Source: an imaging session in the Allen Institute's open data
# The neuron in charge of the spout went quiet, then came back

A neuron in a mouse's motor cortex was given control of a water spout. Over the next fifteen minutes its bursts became four times as frequent, and only one of the 150 cells around it added as many. That looks like a brain learning to operate a machine.

But the cell had been busy beforehand. It went quiet when the task began, as did most of the other cells most active at rest, and about two thirds of its climb only made up that loss. The start signal did not raise its overall rate, and on average its bursts brought water no faster than silence did. Meanwhile its neighbours followed every phase of the trial. This session shows two kinds of activity side by side in one patch of cortex: fast activity tied to the task in many cells and, in the cell wired to the spout, slow bouts that largely ignored it.

## The circuit and the task

Layer 2/3 of motor cortex is a network of interconnected excitatory and inhibitory cells that combines sensory and thalamic input and drives the deeper layers, which send commands toward the body. Normally nobody can say what one of these cells contributes to success. A brain–computer interface settles that by design: the experimenter picks one "conditioned neuron" and makes reward depend on it.

Here 151 excitatory cells were imaged 150 µm deep in the primary motor cortex of a head-fixed, five-month-old female mouse, using the calcium indicator jGCaMP8s. Activity is given as ΔF/F, the fractional rise in a cell's fluorescence. A "burst" means a rapid rise that clearly exceeds the noise, probably several spikes.

On each trial the spout withdrew and, 0.18 s later, a tone sounded. Whenever the conditioned neuron's fluorescence exceeded a threshold, the spout advanced, about 0.4 s later. If it arrived within 10 s, a lick released water. The next trial could not start until the cell had quietened. The mouse earned water on 94 of 96 trials, and the experimenter made the task harder three times, cutting the spout's sensitivity to 36% of its starting value. Two to three minutes of rest were recorded before and after. Between the first rest and the task came a few unrewarded false starts, with a different cell in charge. The session was logged as the mouse's first, although it collected water promptly once offered.

In other mice doing this task, the conditioned neuron roughly doubles its activity within 40 trials, changes more than most of its neighbours, and raises the reward rate. Local connections change too (Daie et al., 2026, preprint). Unless attributed to other work, the measurements below come from this one session.

## 1. The conditioned neuron went quiet, then came back

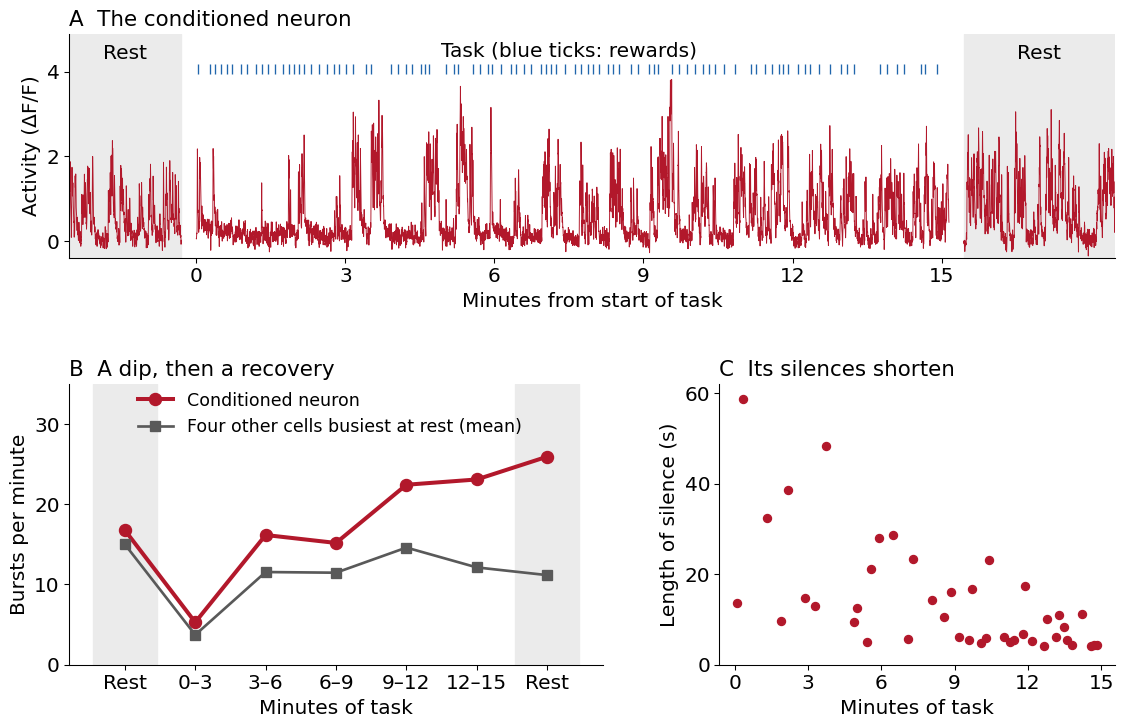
At rest the cell produced 17 bursts a minute. In the first three minutes of the task it produced 5, and just after the second reward it began a silence of 59 s. It regained its resting rate in the next three minutes, reached 23 a minute in the last three, and carried on at 26 a minute in the rest period afterwards, when there was nothing to earn.

The cell worked in bouts. Of its 249 bursts during the task, 84% fell within 24 runs, against about 65% for random timing. The runs typically lasted 11 s, longer than an average trial, with a burst about every 1.4 s. What changed over the session was the silences, which shrank from a mean of 25 s in the first third to 8 s in the last. The runs did not lengthen, and the bursts became slightly smaller, from 1.24 to 1.07 ΔF/F.

The dip was shared. The four other cells that were busiest at rest together lost about three quarters of their bursts at the start of the task, although another, almost as busy, barely slowed. The mean rate of the four went from 15 a minute to 4, then back to 12. Their rebound argues against their having been picked in a chance busy spell. One of them, with no control over the spout, climbed from 3 to 23 bursts a minute and matched the conditioned neuron. The typical cell had few detectable bursts and hardly changed.

A plausible mechanism is that the first rewards brought a state of high engagement, in which inhibition held down the cells that dominate at rest, and that this grip then loosened. Inhibitory cells were not imaged, so this is a guess. The conditioned neuron did end above its resting rate, but that is weak evidence of learning. The other climbing cell did so too. And in 36 s imaged during the false starts, before it controlled anything, the conditioned neuron had already fired about 20 bursts, twice its resting rate.

## 2. Its bouts saved time and then lost it

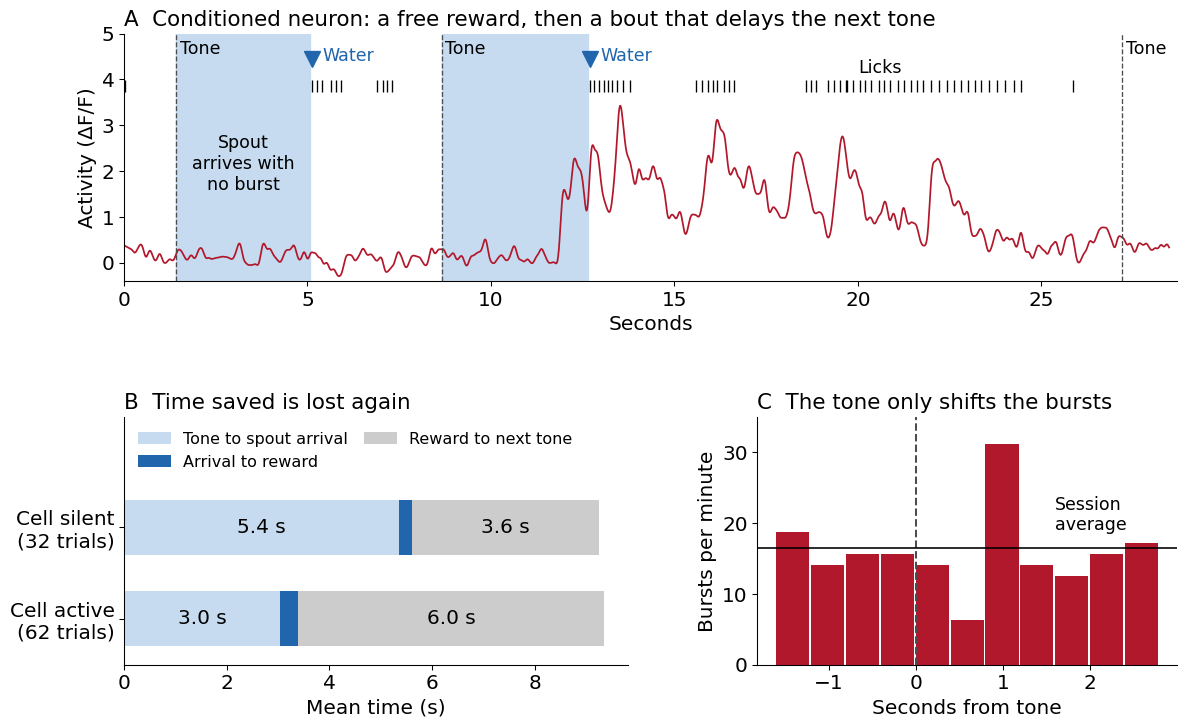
On 32 of the 94 rewarded trials the spout arrived without any detectable burst from the cell. These free rewards made up 16 of the first 23 and none of the last 14. The threshold lay so near the cell's baseline that noise and the glow of surrounding tissue crossed it about a fifth of the time, enough to make the spout creep forward. Isolated spikes too small to see may have helped.

Firing did speed the spout. It arrived in a mean of 3.0 s when the cell was active and 5.4 s when it was silent. But a bout that had begun often ran on past the reward, and the next trial had to wait for it. The pause from reward to the next tone averaged 6.0 s after active trials and 3.6 s after silent ones. Eight pauses exceeded 10 s, the longest lasting 18 s, and during them the mouse often licked the spout dozens of times without further reward.

On average the two effects cancelled. The median active cycle was the shorter, 7.9 s against 9.2 s, but those few long pauses brought the mean to about 9.3 s either way, with an uncertainty of a little over a second on the difference. The reward rate was 6.7 a minute in the first third of the session, 6.5 in the second and 5.3 in the last.

The balance seemed to shift as the task became harder. In the first third active cycles were if anything longer than silent ones, 9.9 s against 8.4 s. In the middle third, when creeping had slowed, they were shorter, 8.6 s against 11.0 s. Both failed trials came at the hardest setting, with the cell quiet for most of the wait. On rewarded trials travel time held steady despite the falling sensitivity, so the cell's extra activity was useful.

Longer pauses are a known side effect of this task, though usually too small to erase the gain (Daie et al., 2026). Here the cell's natural timescale was a poor match to the trial. Any mechanism that strengthens whatever precedes reward would have had little to work with early on, when most rewards followed silence.

## 3. Its bouts followed neither the tone nor the neighbours

A cell under purposeful control should fire when firing moves the spout. This one produced 40 bursts in the 1.5 s before the tones and 39 in the 1.5 s after them. In the last third the counts were 15 and 20, still within chance. Once silent for 4 s, it restarted about six times a minute whether or not the spout was waiting to be moved. Fast trials were often those that caught the cell already in a bout. On the 25 trials when it was active before the tone, the spout arrived in a median of 1.9 s, against 4.1 s otherwise.

The cell may not have been wholly deaf to the start of a trial. It gave only 4 bursts between 0.4 and 0.8 s after the tone and then 20 in the next 0.4 s, where about 10 would be expected in each. Randomly shifted tone times rarely gave such a swing (p = 0.003), although the pattern was noticed after the fact. Brief inhibition followed by a rebound would produce it.

The surrounding cells said almost nothing about when it would fire. Together they predicted at most 5% of its variance in held-out stretches of the recording. For the 14 other cells with the clearest signals the share ranged from about 10% to 82%, with a median near 30%. Its closest partner correlated with it at only 0.18. Tones, rewards, licks and brain motion together explained just 3%.

Motor cortex is known to contain such weakly coupled cells, and in rats they tend to be the ones most closely tied to body movement (Kells et al., 2019). The bouts could therefore reflect a posture or limb movement that was not measured here, or input from outside the imaged plane. A weak tone response does not itself rule out learning. Conditioned neurons are normally chosen for being active and weakly tuned to the tone, and in mice that learn, their gain comes late in the trial (Daie et al., 2026).

## 4. The neighbours mark out the whole trial

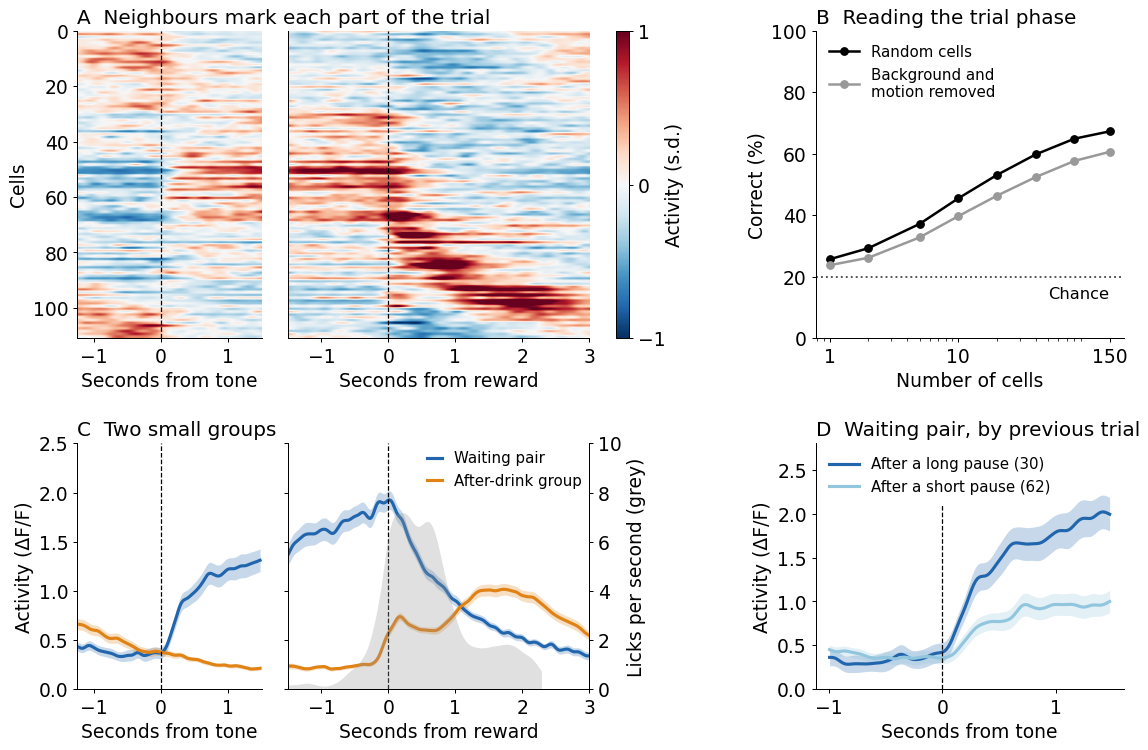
Of the other 150 cells, 111 (74%) changed their activity reliably with the phase of the trial, even after allowing for background glow and brain motion. Twenty-five peaked before the tone, 16 just after it, 29 as the spout arrived, 26 during drinking and 15 after drinking. The figure shows them ordered by one half of the trials and displayed on the other. The sharpest sequence unfolds in the two seconds after the water comes.

Most cells were weak witnesses on a single trial. One randomly chosen cell identified which of these five phases was under way 26% of the time, where guessing gives 20%. Ten cells gave 46%, forty gave 60% and all 150 gave 67%. The information was unevenly spread: two well-chosen cells reached 51% on fresh trials, nearly as much as twenty random ones.

The signal was not confined to cell bodies. The background glow, mostly from the surrounding mesh of axons and dendrites, gave 70%, and small movements of the brain alone gave 40%. With both influences removed, the cells still gave 61%. The likeliest explanation is that the whole patch receives broad input about what the body is doing, and each cell samples a different part of it.

## 5. Two cells hold the wait, and start sooner after a long pause

Two of the strongest cells, about twelve cell widths apart, rose and fell almost as one. Their correlation was 0.83, against 0.01 for a typical pair, and stayed at 0.72 without background and motion. This waiting pair began to rise within about 0.15 s of the tone, prompted by it or by the spout's withdrawal, and stayed active until the water came. On long trials they climbed from 0.3 ΔF/F before the tone to 1.5 after two to three seconds, and to 1.9 as the spout arrived. Their signal halved within a second of reward.

This is the time course an ideal conditioned neuron would have: on at the tone, off at the reward. Yet the pair were about equally active whether or not the conditioned neuron fired (1.4 and 1.6 ΔF/F). A signal suited to the task was present nearby and showed no sign of being passed to the cell that mattered.

The pair's early response varied with the preceding pause. More than 4.5 s after the last reward, the start of a trial raised them by 1.2 ΔF/F. After a shorter pause it raised them by 0.5, though they caught up by the time of the reward. They started from the same level in both cases, so leftover calcium does not explain the difference. A modest link survived allowing for time in the session and for the speed of the current trial (correlation 0.28, p = 0.008).

The variation was not theirs alone. From trial to trial their early response tracked the background glow far across the patch (correlation 0.8) and small shifts of the brain (about 0.55). That suggests a reaction of the whole animal, which may be prompter once it has finished with the last drink. Much of the cortical activity during waiting periods reflects anticipatory movement (Esmaeili et al., 2021), and these cells could be following a held posture or a tongue reaching for a spout still out of range.

## 6. A small group surges as drinking ends

A second tight group of four cells, up to about twenty cell widths apart, had correlations of 0.58 to 0.84. They were nearly silent at rest. As a group they rose modestly with the first licks, but their main surge came about a second after the reward and peaked at 1.7 s. They averaged 0.64 ΔF/F while the mouse drank at seven licks a second, and 0.99 once licking had dropped below two a second. Three cells made this difference; the fourth was about equally active in both periods. The background had already fallen by then, so the surge was their own.

The group skipped the surge on 19 of 94 rewards, and its members varied together from one reward to the next. The surge was larger when the mouse returned for a second round of licks (correlation 0.48). It still appeared, at about 60% of the size, on the 32 trials when the tongue did not return to the spout.

These cells therefore do not simply count licks or announce water. A reasonable guess is that they share an input linked to an optional act that follows drinking, such as swallowing, cleaning the mouth or checking the spout.

## 7. Preferences hold while the active cast changes

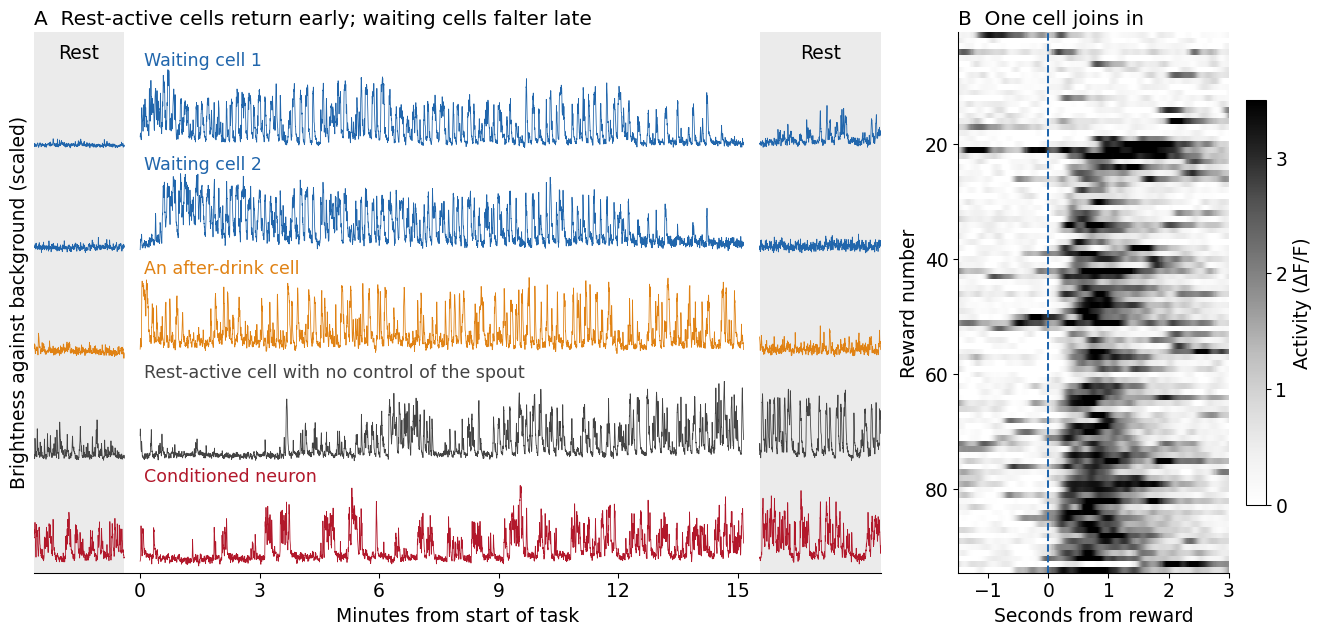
Most cells kept their place in the trial. Among the 111 modulated cells, 62% preferred the same phase in both halves of the session. That is close to the 67% agreement between alternate trials and far above the 21% expected by chance. A readout built on one half was 62% correct on the other.

Strength was less stable. Seventeen cells doubled or halved their modulation between halves, against about six expected from trial-to-trial variation. The most striking one responded strongly to none of the first 18 rewards, then to 62 of the remaining 76. Its mean response jumped from 0.05 to 1.8 ΔF/F. It had produced large bursts at other moments from the start, so it had not simply drifted into focus. Such a sudden switch could reflect rapid strengthening of an input, or a change in how the mouse drank.

The waiting pair moved the other way. Nearly silent in the initial rest, they came on within the first minute, just as the rest-active cells shut down. In the last three minutes their activity during the wait fell from 1.5 to 0.7 ΔF/F, and licks per rewarded trial fell from about 11 to under 9. The image dimmed by about a fifth over the task, and by a quarter around the pair, so optical drift may have contributed. It is unlikely to be the whole story, because one of them still gave large responses on some late trials while missing others.

Over half-minute stretches the conditioned neuron's activity ran opposite to the pair's (correlation −0.63). Most of that came from their opposing trends, and only −0.24 remained without them. It had also regained its resting rate by the sixth minute, long before the pair faltered, so there is no evidence that one suppresses the other.

## What this session suggests

The measurements show a conditioned neuron that changed how often it entered its bouts, with no sign of learning when to start or stop them. Around it, a largely stable population tracked the trial closely, and small groups of scattered cells acted almost as units.

One interpretation is that engagement in the task swapped one set of active cells for another. The rest-active cells returned within minutes, perhaps as novelty wore off, and the waiting pair faltered later, perhaps as thirst eased. Reinforcement may have added to the conditioned neuron's recovery. One cell in one mouse, without measures of arousal or body movement, cannot separate engagement from learning. The interpretation does make a prediction: cells that are busy at rest should dip and recover in the same way when water is delivered regardless of what they do.

